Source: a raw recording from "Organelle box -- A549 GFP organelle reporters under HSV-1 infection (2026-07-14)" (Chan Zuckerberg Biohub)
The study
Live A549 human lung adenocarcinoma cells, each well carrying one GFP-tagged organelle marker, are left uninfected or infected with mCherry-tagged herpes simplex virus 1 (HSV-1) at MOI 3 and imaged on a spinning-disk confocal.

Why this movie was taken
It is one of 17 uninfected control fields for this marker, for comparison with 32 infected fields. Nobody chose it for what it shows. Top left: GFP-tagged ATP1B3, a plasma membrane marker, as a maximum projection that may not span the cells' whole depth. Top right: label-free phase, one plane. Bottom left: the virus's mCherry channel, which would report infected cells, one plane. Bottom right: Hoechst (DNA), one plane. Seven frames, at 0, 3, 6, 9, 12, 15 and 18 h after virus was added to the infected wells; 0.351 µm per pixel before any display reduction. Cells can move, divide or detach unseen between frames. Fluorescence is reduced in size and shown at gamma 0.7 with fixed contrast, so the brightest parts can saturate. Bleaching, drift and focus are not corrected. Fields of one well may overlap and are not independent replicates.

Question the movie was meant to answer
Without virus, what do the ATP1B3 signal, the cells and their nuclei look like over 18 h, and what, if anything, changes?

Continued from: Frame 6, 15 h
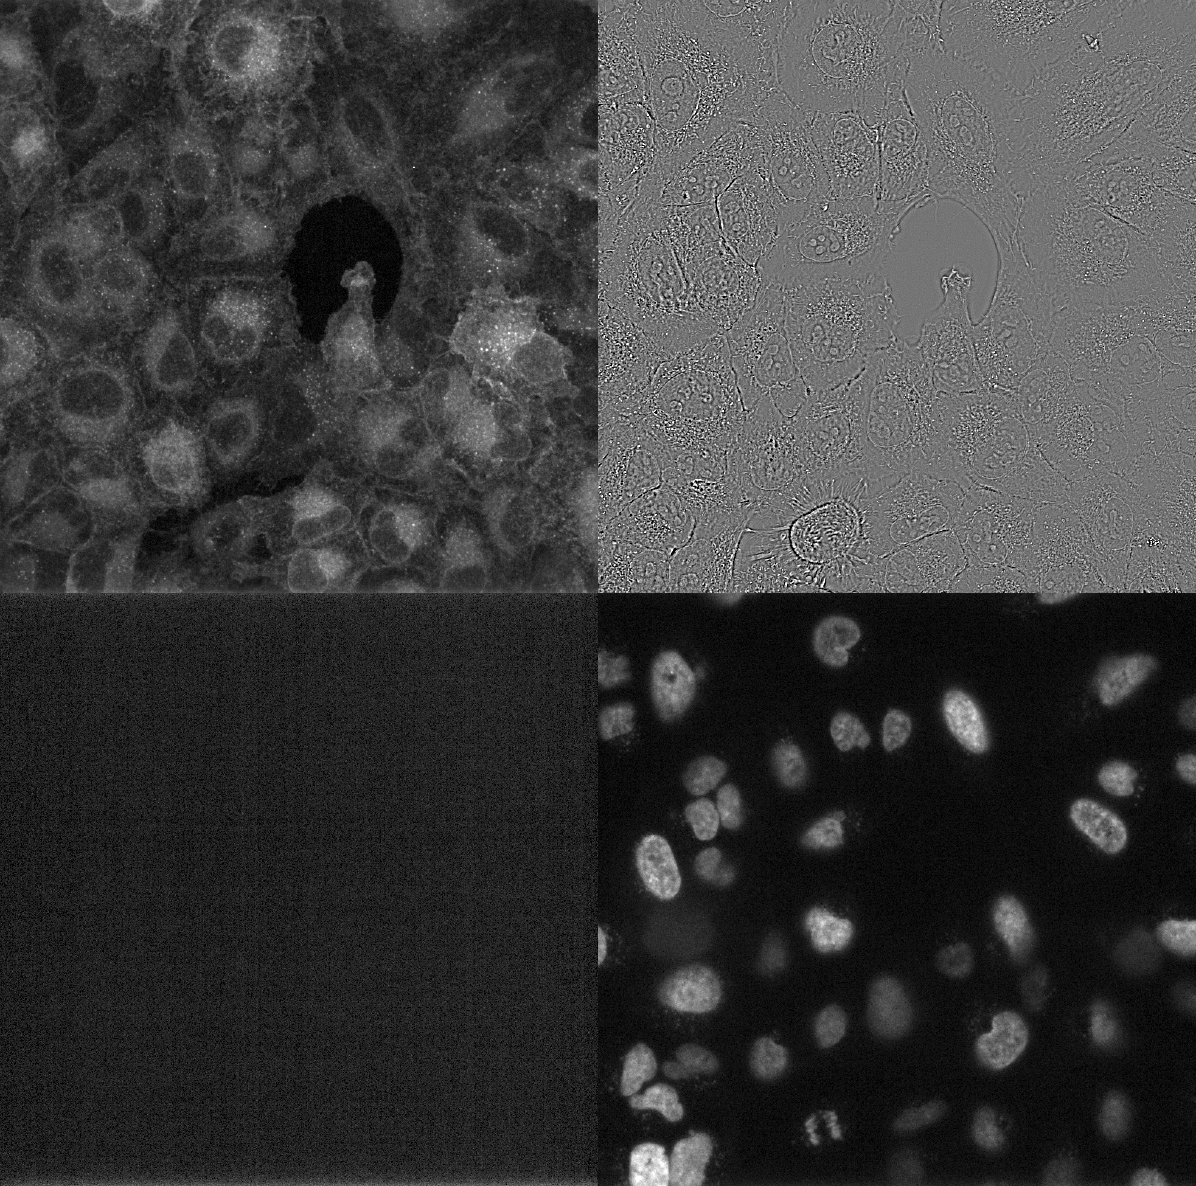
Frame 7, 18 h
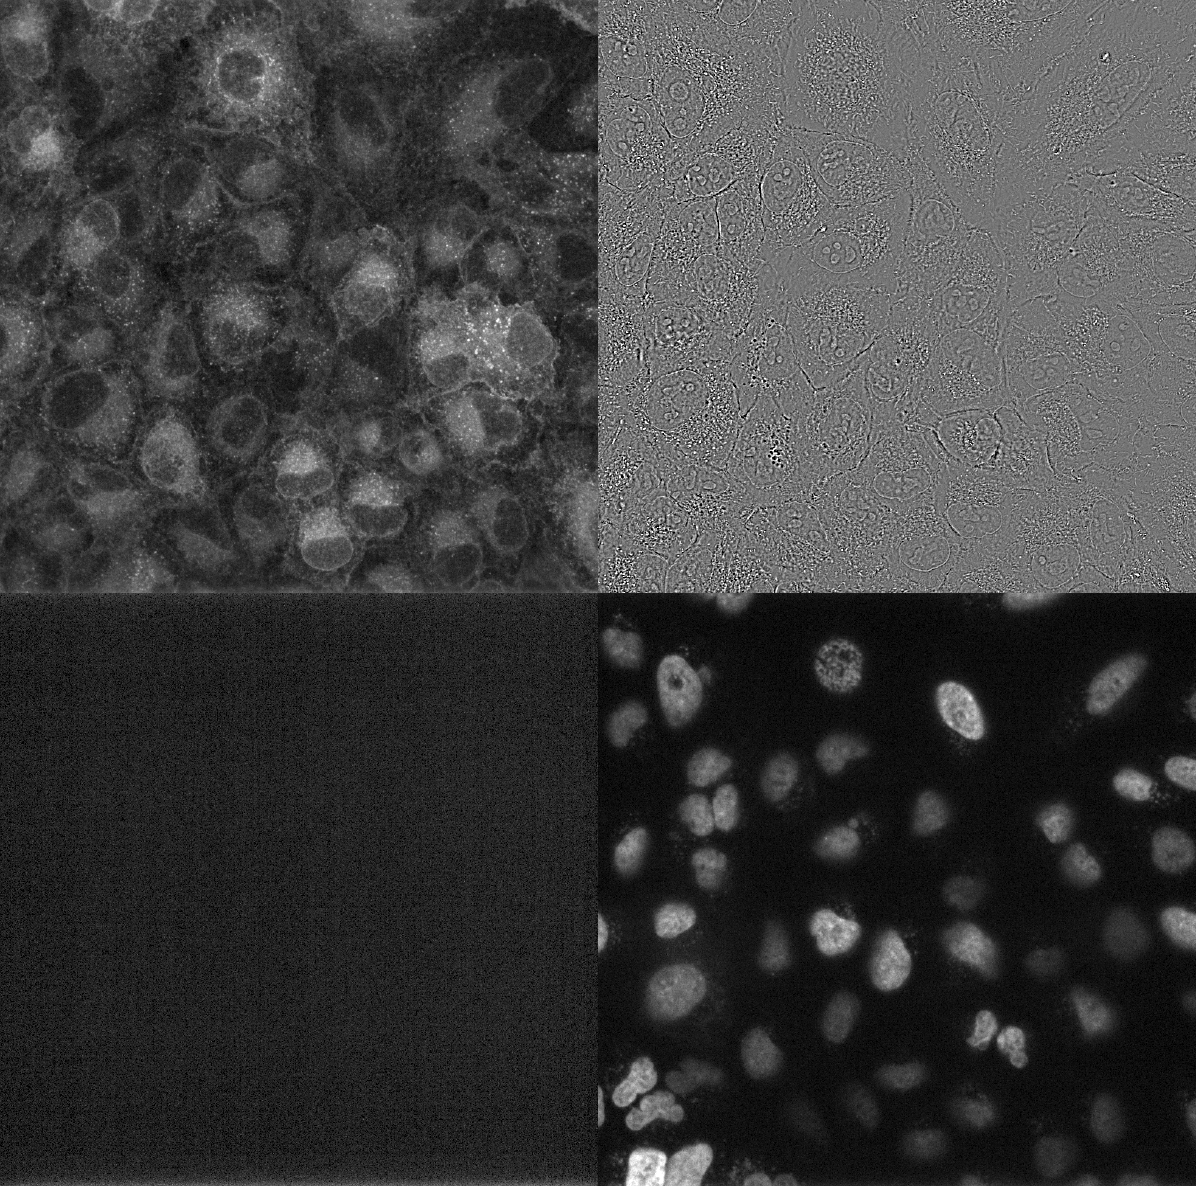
The sheet has now closed its gap by migration while division keeps adding cells. Cells cover the last opening, and a nucleus now sits near its former upper edge; it may belong to one of the two presumed daughters above, since only one clear nucleus remains there. Nuclei below have also shifted inward.

At least two further divisions probably occurred: the notched lower-right nucleus has become two small lobed ones in compact neighbouring cells, and an elongated right-hand nucleus has given way to a pair. The upper cell's nucleus has changed from notched to round with thread-like chromatin, and its nucleoli are no longer visible in phase, suggesting prophase while the cell remains spread. The earlier anaphase cell is no longer rounded, its neighbouring cleft has filled, and two dim nuclei lie where it stood, consistent with mitotic exit.

ATP1B3 remains weak at most contacts. Many small cells hold it in a cap beside the nucleus, which could be ER or Golgi or simply thicker cytoplasm, since perinuclear signal relative to the rest of the cell is on average no higher than at 0 h. One bright right-hand cell has stronger puncta, possibly endosomes or lysosomes. Without viral signal, crowding, mitotic chromatin and this weaker contact pattern belong to the baseline.

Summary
Uninfected A549 cells maintain a patchy sheet that spreads by migration and grows by division, with ATP1B3, the β3 subunit of the sodium pump, marking their surface and trafficking compartments. At 0 h the cells bordered a wide opening, with ATP1B3 outlining contacts and filling many small puncta. Open substrate fell from about 33% of the field at 0 h to 14% at 9 h and none at 18 h as lamellae and nuclei advanced, although one margin briefly pulled back and left strands. Two cells looked like prophase at 6 h, and four small cells stood in their place at 9 h, when another was in prometaphase. By 12 h small, often paired nuclei had appeared nearby; anaphase was probable at 15 h, and one nucleus resembled prophase at 18 h. Nuclei roughly doubled, from about 30 to 56, though entry from outside probably contributed. ATP1B3 lost about a third of its average brightness by 6 h, more at contacts and puncta, then held steady. No viral signal appeared.

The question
This movie answers it largely. Without virus, the sheet migrates, closes its gap, divides and crowds. Nuclei are mostly oval at first, but notched, lobed, small paired and mitotic forms all occur, so none alone indicates infection. ATP1B3 fades at contacts and in puncta, mainly between 0 and 6 h; perinuclear signal fades too, so a shift of protein inward is not shown. Two other uninfected fields, one from another well, show the same early fading. In one of them Hoechst focus did not change, and in this field most puncta were lost before nuclei sharpened, so Hoechst focus is a poor sole explanation. The plateau after 6 h argues against steady bleaching alone. Settling after plating, dye addition or medium change could contribute, but nothing here tests this. By contrast, one infected field opened gaps as cells rounded, its chromatin moved to the nuclear rim, and mCherry appeared. Three-hour gaps hide most divisions, and these few fields cannot set the range of normal.

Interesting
First, small cells that look newly divided, from 9 h and especially below the former gap at 18 h, hold ATP1B3 in a cap beside the nucleus. On average such asymmetry is no stronger than at 0 h. From other work, unassembled pump subunits stay in the ER (PMC8192048), so the cap could be retained subunit, Golgi or simply thick cytoplasm. I am confident of the pattern, not its cause. Full z-stacks, surface labelling and ER and Golgi markers would separate these.

Second, several presumed daughters keep lobed nuclei, at the lower left from 15 to 18 h and at the lower right at 18 h, and small Hoechst bodies lie beside some nuclei. Nuclear reassembly, crowding, or missegregation worsened by Hoechst and light (phototoxicity is reported for Hoechst dyes, PMC10509460) could explain this. Confidence is moderate for the shapes, low for micronuclei. Lamin and centromere labels, fast imaging and dye-free controls would test it.

Third, the hole's upper and right edges changed from ragged at 6 h to smooth arcs by 12 h, while a ruffled tip still entered from below at 15 h, suggesting a contractile actin cable alongside protrusion. Confidence is low to moderate; actin and myosin imaging, with laser cuts at the margin, would test it.

